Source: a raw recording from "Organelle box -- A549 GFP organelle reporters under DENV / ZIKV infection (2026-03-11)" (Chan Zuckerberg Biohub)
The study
Live A549 human lung adenocarcinoma cells, each well carrying one GFP-tagged organelle marker, were imaged in 3D every 6 h on a spinning-disk confocal under four conditions: two uninfected replicate wells, Dengue virus and Zika virus.

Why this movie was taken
It is one field of the uninfected control, well B4, from a collection pairing organelle reporters with label-free images; nobody chose it for what it shows, so it may be uneventful. With this marker there are 17 uninfected, 9 Dengue and 9 Zika fields; fields of one well may overlap and are not independent replicates. Left panel: GFP-tagged RPL36, a marker for ribosomes, as a maximum projection that may not span the whole cell depth, with gamma 0.7 and fixed contrast; the brightest parts can saturate. Right panel: the same field in label-free phase, reconstructed from brightfield, one plane. Only 4 frames, at 0, 6, 12 and 18 h after the first; cells can move, divide or detach unseen between them. 0.353 µm per pixel. No correction for bleaching, drift or focus was added. Predicted nucleus and membrane channels are not shown. No virus was added to this well.

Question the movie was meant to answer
Without virus, what do the RPL36 signal, the cells' shape and their number do over 18 h, as a baseline for the infected wells?

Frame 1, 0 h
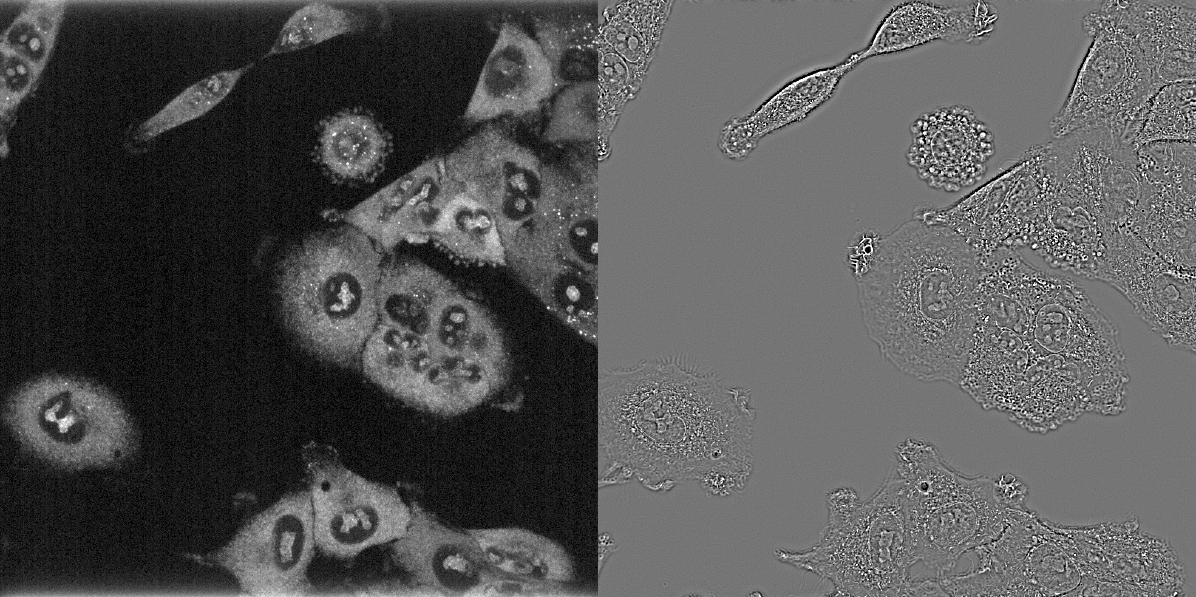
These A549 lung carcinoma cells are growing below confluence, and RPL36-GFP shows where they build and keep large ribosomal subunits. RPL36 is made in the cytoplasm and imported into the nucleus. In the nucleolus it joins new rRNA in pre-60S particles, which are exported to translate proteins. The marker fits that cycle here, filling the cytoplasm and the irregular, often lobed nucleoli while the nucleoplasm stays dark. The pattern suggests active ribosome production, though one image cannot give its rate, and some signal could be free tagged protein.

Most cells are spread, in contact in patches or alone with ruffled edges; about 23 nuclei share some 42% of the field. Two spindle-shaped cells remain joined by a thin bridge, probably sisters finishing separation, although a contact between migrating neighbours is possible. One rounded cell is covered in blebs and carries RPL36-bright puncta, also seen in some spread cells. It still shows a dim nucleus around a central RPL36 body, probably a nucleolus, so mitosis is unlikely; it may be loosely attached and spreading, or dying.

In the central cluster, one cell, or two or more tightly apposed cells, holds several nuclei of very unequal size. Many of the small ones contain RPL36-rich bodies, so they probably carry rDNA and form nucleoli. Faulty chromosome segregation is a likely origin, and with no virus added, such nuclei belong to the baseline. The next 18 h test how stable ribosome distribution, shape and number are without infection.

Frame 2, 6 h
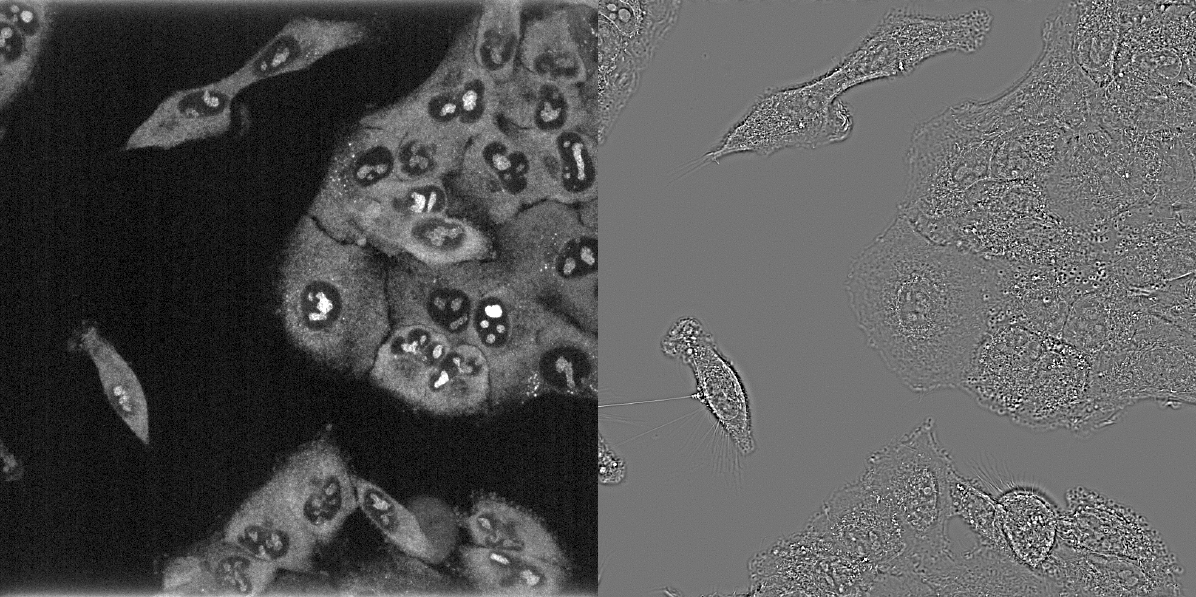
The cells have spread and closed ranks: the upper group and the central cluster, separated by a gap at 0 h, now form one continuous island, probably through migration and actin-driven spreading. The lowest group stays apart. RPL36 keeps its cytoplasmic and nucleolar pattern, so ribosome production probably continues. Several nucleoli look brighter, perhaps from more pre-60S material or simply because flatter cells sit better within the projection.

In the lowest group, one cell has rounded up smoothly on retraction fibres, with dim, diffuse RPL36 and no visible nucleolus. This fits mitosis, when nucleoli disassemble. The dimness is probably mostly height, since a rounded cell rises out of the imaged depth, which could also hide a nucleolus. The blebbing cell is no longer recognisable, but a spread margin cell near its place has nucleoli and carries similar RPL36 puncta. This favours respreading over death, without proving that it is the same cell. The isolated spread cell is replaced by a smaller spindle with retraction fibres, possibly a daughter or the same cell contracted.

The spindle pair now shares a broader contact, weakening the idea of final abscission. A clear border separates the small-nuclei region from the neighbouring pair of large nuclei, so the 0 h cluster was more than one cell.

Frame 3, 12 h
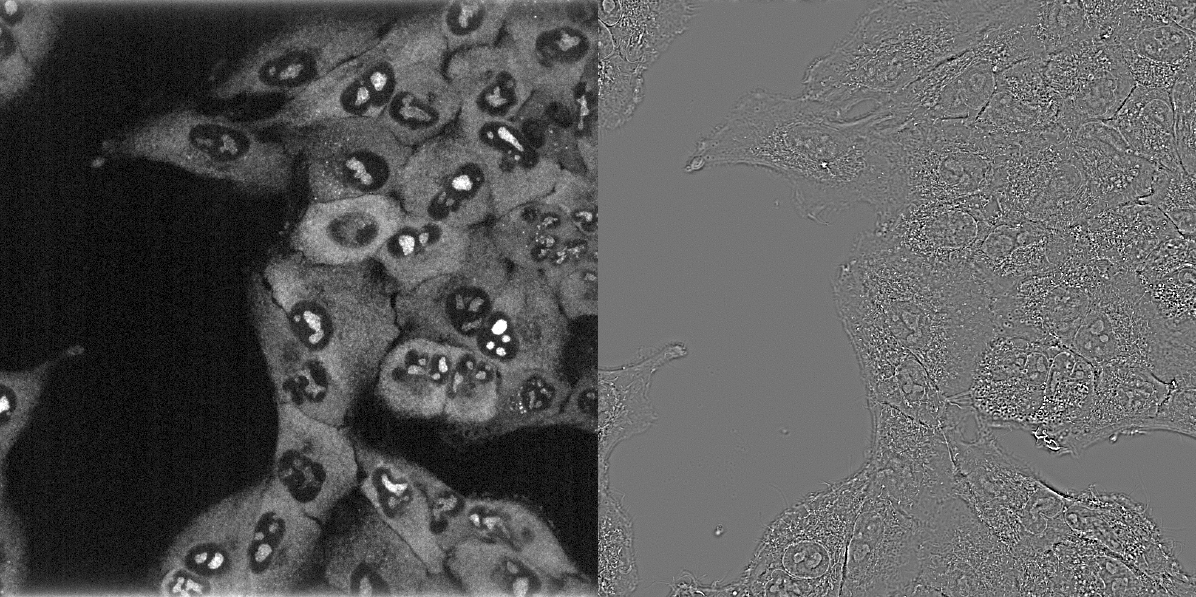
The A549 cells keep closing their gaps by migrating and spreading without losing contact, and cover about 60% of the field, up from about 49% at 6 h. The lowest group, still separate at 6 h, now joins the main island through a bridge of cells along its free edge, leaving only a notch beside it. The spindle pair has probably flattened into the upper margin. About 38 nuclei are in view, up from about 30, but cells entering the field could explain this as well as division.

The round, probably mitotic cell is gone, and spread cells with distinct nucleoli occupy its area. That fits mitotic exit and nucleolar reassembly, but its daughters cannot be traced.

RPL36 still marks cytoplasm and nucleoli. One margin cell appears to keep almost the same lobed nucleolus, suggesting stable organisation. Its neighbour has brighter cytoplasm and a hazy, full-sized nucleus without compact nucleoli. The nuclear outline persists, so it is perhaps entering mitosis, or simply thicker.

The region of many small nuclei survives with its RPL36-rich bodies intact, and a cleft now divides it into two cells, each with its own share. They are probably sisters or close neighbours, and their abnormality is tolerated for at least 12 h.

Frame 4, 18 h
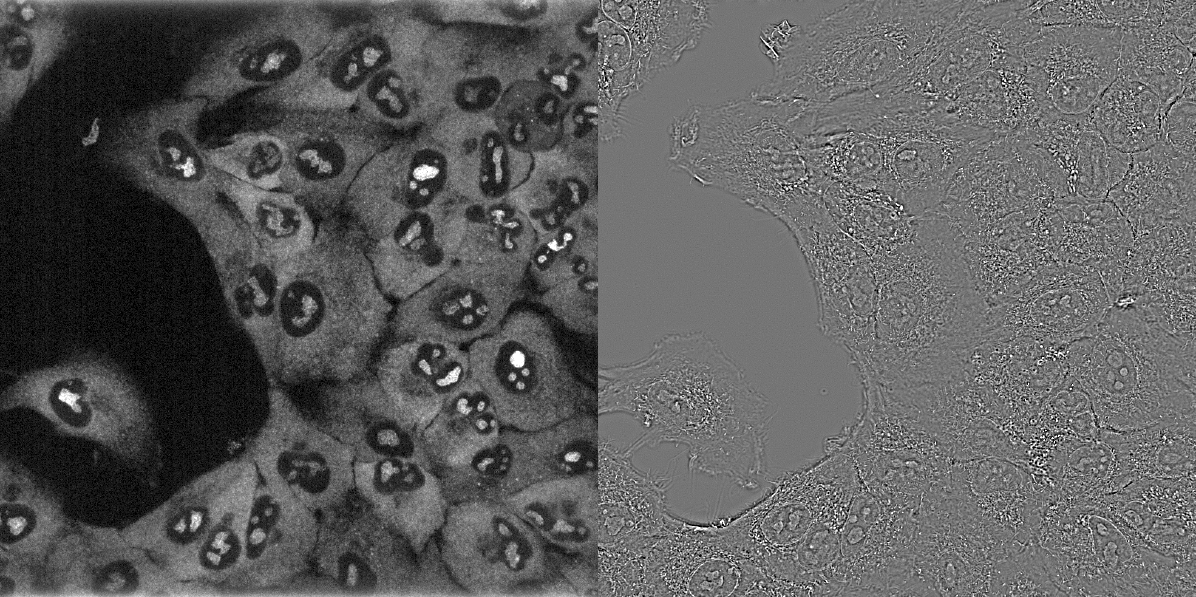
The A549 sheet keeps spreading into free space, from about 60% to 76% of the field. Cells fill the notch between the lower group and the main island, while the sheet also extends along the bottom to meet cells at the margin of view. Its outer free edge is now a smooth curve that may be under actomyosin tension. The lone cell beyond it, mostly out of view and trailing a thin tail at 12 h, has come in with a broad lamella.

The cell with bright cytoplasm and a hazy nucleus has probably divided: two neighbouring, relatively bright cells with smaller nuclei and irregular nucleoli now lie near its place. That favours mitotic entry at 12 h, although division itself was missed.

RPL36 still marks cytoplasm and nucleoli. One nucleus keeps the large nucleolus and three small ones it had at 6 h, so this organisation can last about 12 h in interphase. A border now separates it from its former companion, so the pair of large nuclei was probably two cells. The two cells with many small nuclei have flattened and dimmed slightly, probably because they are thinner. Another cell, with two small nuclei, holds only about half its neighbours' cytoplasmic RPL36, from lower expression or position.

Uninfected baseline: nuclei rise to about 45, but no faster than the ground they cover, so the cells expand as a sheet without clear crowding, with RPL36 distribution largely stable.

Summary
A549 cells import newly made RPL36 into the nucleus, assemble it into pre-60S particles in nucleoli and export these to the cytoplasm. RPL36-GFP fits that cycle at every time point: nucleoli and cytoplasm are bright and nucleoplasm is dark. It shows where the protein sits, not how fast ribosomes are made; in HeLa cells, ribosomal proteins enter the nucleus in excess and unassembled copies are degraded there (PMC1885954).

At 0 h the cells form separate patches, with a spindle pair, an isolated spread cell and one blebbing, punctate cell. By 6 h the upper and central groups have joined, and a punctate spread cell near the blebbing cell's place suggests, without proof, that it respread. A smoothly rounded cell on retraction fibres, dim in RPL36 and without a visible nucleolus, is probably mitotic. By 12 h cells bridge the lowest group to the main island. By 18 h they fill the notch and share a smooth free edge. Two bright neighbours near the place of the hazy-nucleus cell of 12 h are probably its daughters. Migration, spreading and probably division together turned patches into a sheet with nucleoli still present.

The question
The movie answers partly. RPL36 keeps its distribution in all four frames, with one probable mitotic exception at 6 h and a hazy nucleus at 12 h. The typical signal over cells falls by about 10% over 18 h, and it falls in three other uninfected fields too; thinning or bleaching could explain this. Nucleoli look brighter after 0 h here, and saturation rises or nucleoli brighten in those fields as well, but flattening, focus and saturation prevent reading this as more ribosome production. Shape changes clearly: separate, partly ruffled or blebbed cells at 0 h become a mostly flat, contacting sheet by 18 h. Visible nuclei roughly double by eye, from about 23 to 30, 38 and 45, through some mix of division and entry into the field. Covered ground grows in step, from about 42% to 76%, so there is no clear crowding. No division was caught from start to finish. One field cannot represent the well or show infection differences.

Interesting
1. Several cells at 0 h have beaded edges and RPL36-bright cytoplasmic puncta. Puncta per covered area fall about threefold by 18 h, partly because the sheet grows, and fall in three other uninfected fields. The cells may be recovering from handling, with puncta marking lysosomal ribosome turnover, aggregates or autofluorescence. Confidence in the change is good, in the cause low. Test: earlier imaging, LAMP1 co-labelling and untagged cells.

2. Two apposed cells, divided by a cleft visible at 12 h, carry many small nuclei or nuclear lobes with RPL36-rich bodies through 18 h; other cells show similar fragmentation at 12 and 18 h. They may be sisters of a faulty mitosis whose fragments retain rDNA. Survival need not mean cycling: in RPE1 cells with p53 knocked down, multinucleation blocks entry into S phase (PMC8035210). Confidence is moderate for abnormal nuclei, low for origin. Test: 10-minute imaging with H2B, lamin staining and rDNA FISH.

3. Neighbouring nuclei differ in nucleolar form: some hold compact, very bright bodies, others dim, lobed ones. One nucleus with a large body and three smaller ones probably persists from 6 to 18 h. This may reflect ribosome-production state, cell-cycle stage or reporter level, which also differs, as one 18 h cell has about half its neighbours' cytoplasmic signal. Confidence is high for the variation, low for cause. Test: EU incorporation with UBF, fibrillarin and cell-cycle markers.

